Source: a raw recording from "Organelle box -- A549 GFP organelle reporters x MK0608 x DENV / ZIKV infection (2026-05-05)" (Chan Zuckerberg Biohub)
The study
Live A549 human lung adenocarcinoma cells carry one GFP organelle marker and one mCherry virus reporter. Wells combine MK-0608, an inhibitor of viral genome replication, or its solvent DMSO with dengue virus, Zika virus or no infection. Imaging is by spinning-disk confocal every 6 h.

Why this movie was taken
It is one of 16 fields of the uninfected, DMSO-treated control well; no virus or antiviral was given. Top left: GFP-tagged TOMM20, marking the mitochondrial outer membrane. Top right: label-free phase, one plane. Bottom left: mCherry pAL40, a dengue infection sensor; from general knowledge, such sensors are anchored in the endoplasmic reticulum and enter the nucleus when cut by the viral protease. Bottom right: merge, GFP green, mCherry magenta. Four frames, at 0, 6, 12 and 18 h after the first; 0.353 µm per pixel. GFP is a maximum projection that may not span the full cell depth. Fluorescence is reduced in size and shown at gamma 0.7 with fixed contrast; the brightest parts can saturate. Bleaching, drift and focus are uncorrected. Cells can move, divide or detach unseen between frames, and fields may overlap.

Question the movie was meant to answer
Without virus or antiviral, how do the mitochondrial marker, the sensor and the cells look over 18 h, and does anything change?

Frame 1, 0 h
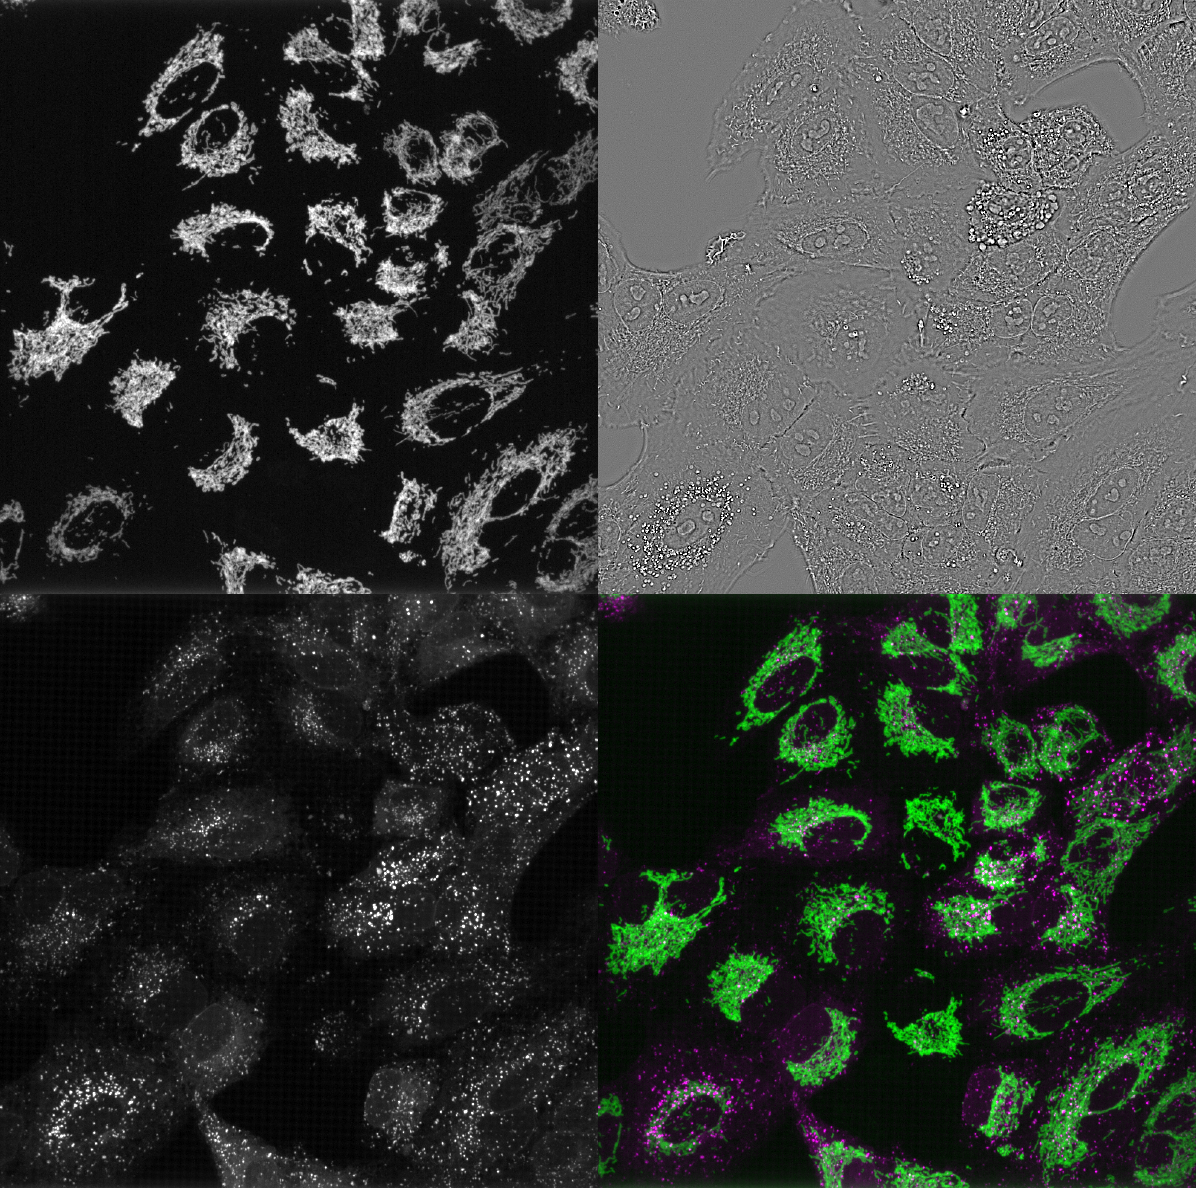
These A549 cells, an alveolar type II-like carcinoma line, are uninfected and serve as the baseline for what virus or MK-0608 might change. TOMM20, a receptor of the outer-membrane import complex, outlines mitochondria, which constantly fuse, divide and travel along microtubules. The sensor should stay tethered to the ER until the dengue protease cuts it and frees mCherry to enter the nucleus; a related ER-anchored reporter stayed out of nuclei in mock-infected cells (PMC9640912). With no protease here, any nuclear signal would be background.

At the start the cells look healthy, with clear nuclei and nucleoli in phase. They form a spread sheet broken by one large opening at the upper left and four smaller gaps, together about 14% of the field. Mitochondria form dense tubular networks that ring the nucleus or gather in a crescent on one side, with little sign of widespread fragmentation. Marker brightness differs between cells, probably reflecting expression level, and a patch of cells low in the sheet carries neither signal, so not every cell reports.

The sensor gives a dim cytoplasmic haze plus bright puncta, very unequal between cells, and no nuclei stand out as strongly filled. A few nuclei carry an even haze about as bright as the nearby cytoplasm, bounded by a brighter rim that fits sensor in the nuclear envelope; the haze could be slight leakage or overlying ER. The puncta are probably lysosomes or aggregates, since mCherry keeps fluorescing in lysosomes (PMC3931630). A few cells are packed with refractile granules, perhaps lipid droplets, lamellar bodies or vacuoles, so the culture is already heterogeneous without infection.

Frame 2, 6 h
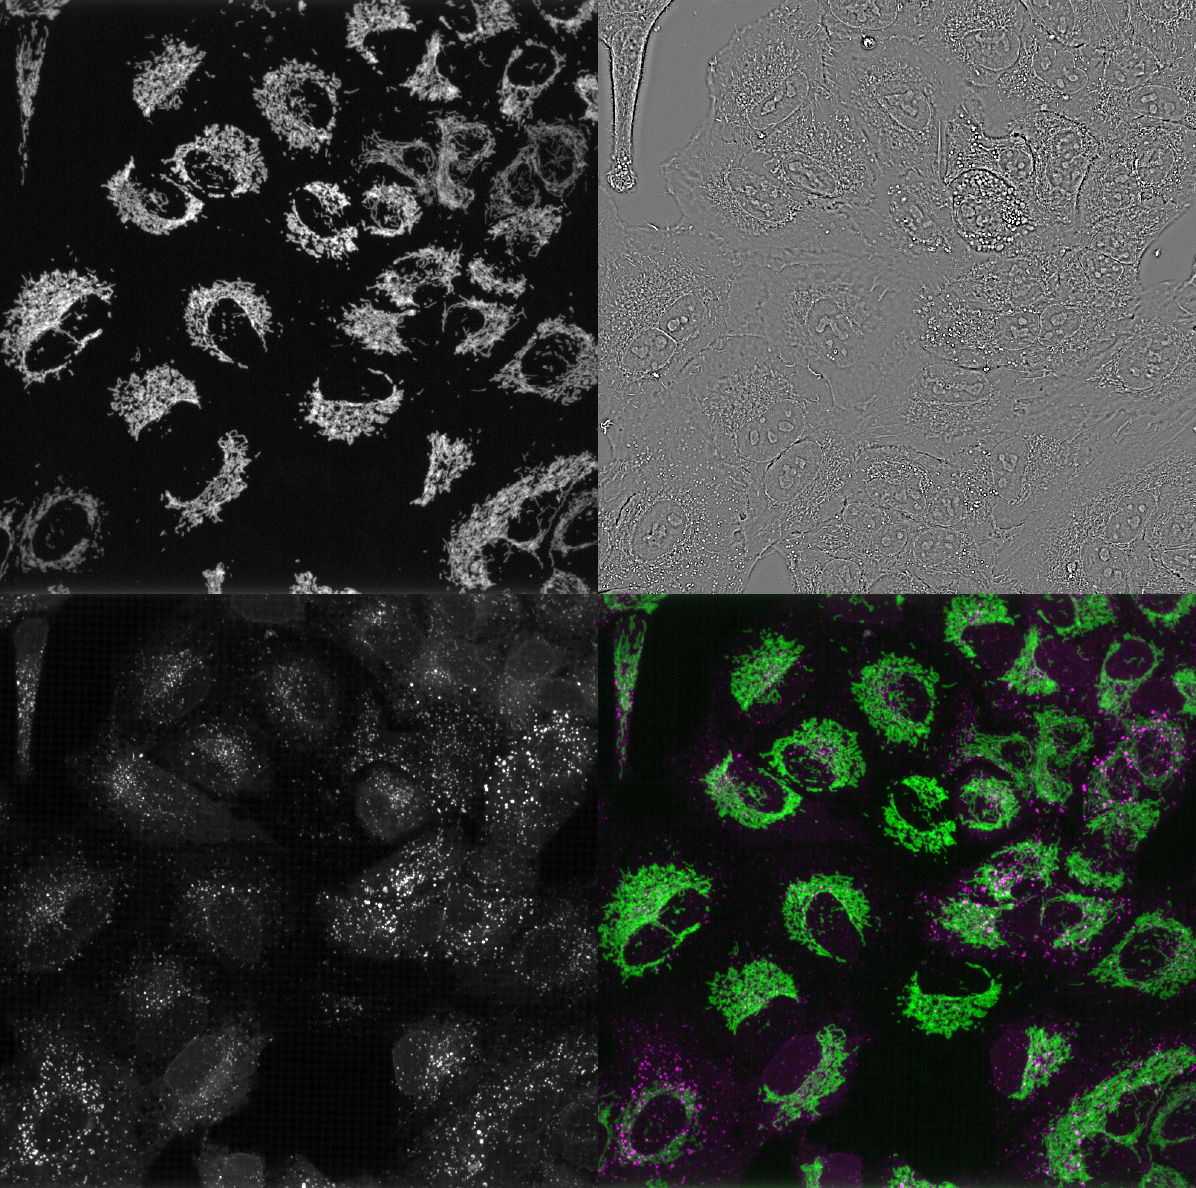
The uninfected sheet keeps spreading and rearranging, as motile epithelial cancer cells do. The main change is at the upper left, where the large opening has shrunk from about 4,400 to 1,700 µm². Cells have also filled the upper-right and left gaps and more than halved the gap at the right edge, probably by extending actin-driven lamellipodia, though migration from outside the field would also contribute. A slender cell with a tapering process has entered the open space at the upper left and is probably migrating. No mitotic cell is caught, but a division could finish between frames.

Mitochondria stay networked, while several crescents have turned or changed shape around their nuclei, consistent with microtubule transport and cell movement. Some tubules look shorter, but a projection cannot establish fission.

The sensor remains punctate, and no nucleus fills strongly. Haze in the nuclear region persists at a similar or slightly lower level in the same lower cells, which favours stable background over progressive cleavage. The most granule-packed cell is now rounder yet keeps its mitochondrial network, so it is not obviously dying. In the lower-left cell, the coarse granules around the nucleus have given way to finer specks scattered through the cytoplasm while the sensor puncta persist, perhaps from granule dispersal and partly a focus difference.

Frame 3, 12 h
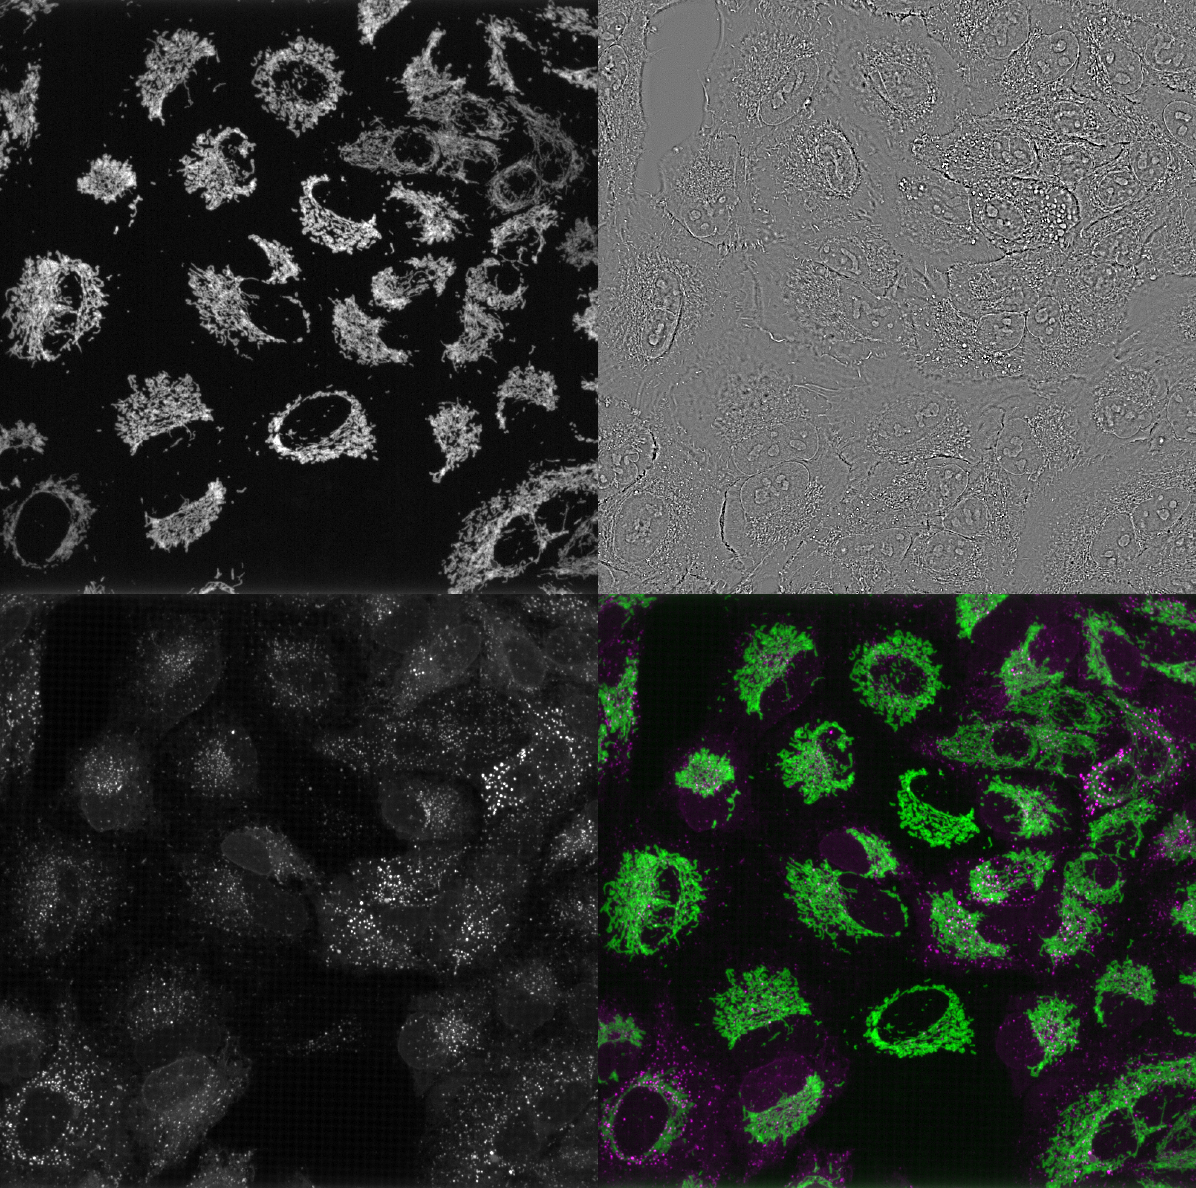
The uninfected cells keep spreading and moving. They have covered the lower-left gap and narrowed the upper-left opening further, to about 1,200 µm², where a broader cell now borders the space beside the earlier slender one's position. That cell may have flattened, or a neighbour may have moved in.

One division is probable. A hazy cell with a single large mitochondrial crescent seems to be replaced by two cells with smaller mitochondrial clusters, now separated by neighbours. Both carry similar sensor haze, and their nuclei, about 220 and 170 µm², are each much smaller than the roughly 350 µm² nucleus of the presumed mother. Without the mitosis itself, migration remains an alternative.

Mitochondria remain tubular and well networked, which argues against progressive fragmentation. One crescent now encircles its nucleus, probably through microtubule-based transport as the cell reshaped.

The sensor stays largely punctate. Haze fills the nuclear region of a few cells, including both presumed daughters at about the mother's level, without the strong nuclear filling expected after cleavage. This is baseline variation to allow for in infected wells. The rounded granule-packed cell has flattened again, supporting viability.

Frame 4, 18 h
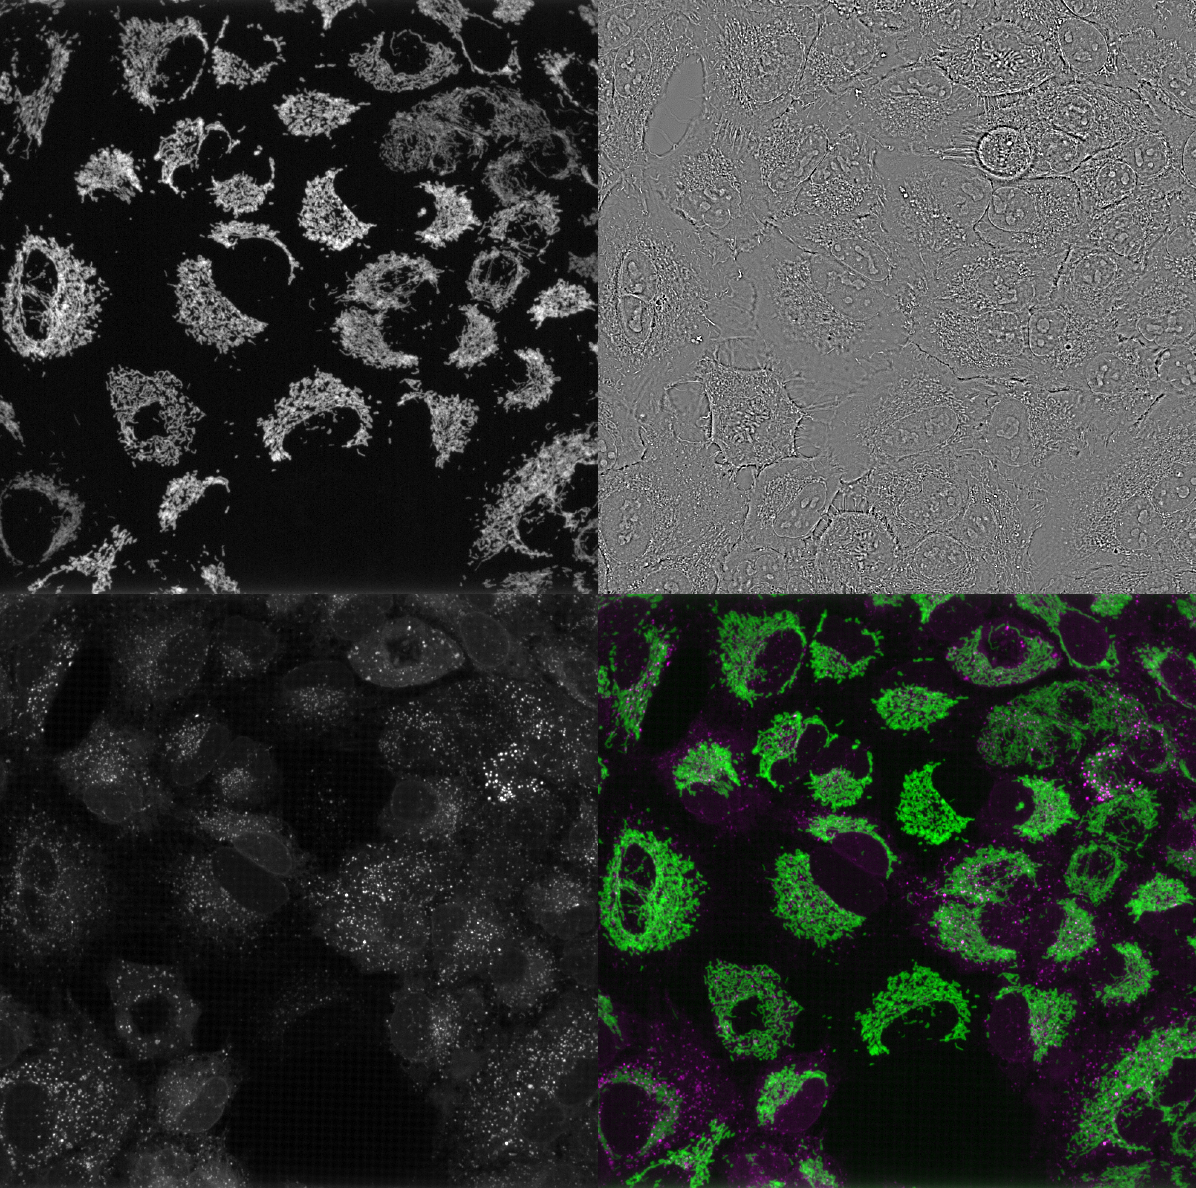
Several uninfected cells are now in mitosis. A lower-left cell, a cell near the top and one at the bottom edge each show a cluster of short, thick rods in phase, condensed chromosomes with no nuclear outline or nucleoli, which fits prometaphase. The lower-left cell had an intact nucleus with nucleoli 6 h ago; it has since pulled in its edges to a spiky outline with retraction fibres, the start of mitotic rounding. In the lower-left and top cells the sensor haze brightens, probably because the cells are thicker, and surrounds a dark chromosome area where sensor is only about 20–40% of its surroundings. That is expected for an ER protein, since the spindle region is largely free of ER and vesicles (PMC10336565). Mitochondria surround the same area and stay threadlike. The bottom cell lies mostly in a patch without either marker.

In the dim upper-right group, an elongated cell has pulled in its process and rounded to about 18 µm, leaving retraction fibres. A short row of dense bars across its middle may be chromosomes aligned at metaphase, though partial detachment is not excluded.

Other divisions have probably finished. One cell left of centre has become two adjacent cells with smaller mitochondrial clusters and separate nuclei; the ring-shaped network above may have been replaced in the same way, though less certainly. Interphase nuclei show only faint sensor haze, mitochondria remain tubular, the granule-packed cell has fewer visible granules, and the upper-left gap has shrunk to an oval of about 360 µm².

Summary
These uninfected A549 cells form a motile, dividing epithelial sheet in which spreading, mitosis and mitochondrial remodelling continue together. At 0 h, TOMM20 marks dense tubular networks ringing nuclei or gathered to one side, though a patch of cells carries neither marker. The large upper-left opening shrinks from about 4,400 µm² at 0 h to 1,700, 1,200 and 360 µm² at 6, 12 and 18 h, and the smaller gaps close by 12 h, probably by actin-driven spreading and migration. Mitochondrial crescents turn and reshape around nuclei, consistent with microtubule transport and cell movement, but the networks stay tubular. By 12 h one cell has probably become two, and at 18 h two more sites look similar. At 18 h three cells hold condensed chromosomes without a nuclear outline, and a fourth, rounded on retraction fibres, may be in metaphase. Anaphase is not caught.

The sensor is designed to stay on the ER until dengue protease cuts it. Here it remains cytoplasmic haze and puncta, probably lysosomal or aggregated, and no nucleus fills strongly.

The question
The movie answers this partly. Without virus or antiviral, mitochondria remain networked in all four frames, without widespread fragmentation. The sensor remains largely punctate; even haze in some nuclei at every time, about as bright as nearby cytoplasm, sets a background for scoring infection. Puncta stay about as numerous, but the brightest dim by roughly 40% over 18 h. The same decline appears in two other DMSO fields of this well and in an uninfected MK-0608 field, so it is not particular to this field or to DMSO; bleaching is likely, and falling sensor brightness alone should not be read as biology. The cells do change: gaps close, shapes and networks rearrange, and cells divide, with mitosis directly visible at 18 h. I see no clear cell death. Six-hour gaps hide most of each mitosis and any brief fission. One field also cannot show DMSO's own effect or represent the whole well.

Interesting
1. Mitosis changes the sensor pattern without any protease. In the spiky cell and the one near the top at 18 h, haze brightens around a chromosome area holding only about 20–40% of the surrounding signal, as expected when ER is kept out of the spindle region (PMC10336565). Confidence in mitosis is high because phase shows the chromosomes. Whether sensor enters re-forming daughter nuclei is untested; a DNA dye and imaging every 5 min would show it and let mitotic cells be excluded from infection scoring.

2. The large lower-right cell and a left-edge cell hold two closely apposed nuclei beside one shared mitochondrial network at all four times, and no cell border appears between the nuclei in phase. They are probably binucleate, perhaps from a failed cytokinesis before filming. Confidence is moderate to high. A membrane label and DNA stain would test it.

3. Refractile granules in the lower-left cell give way to fine scattered specks by 6 h, and the granule-packed cell has fewer by 18 h. Lipid droplets may be consumed or dispersed, or lamellar bodies secreted. Confidence is low because phase is one plane. BODIPY, a lamellar-body marker and z-stacks would separate these from focus.

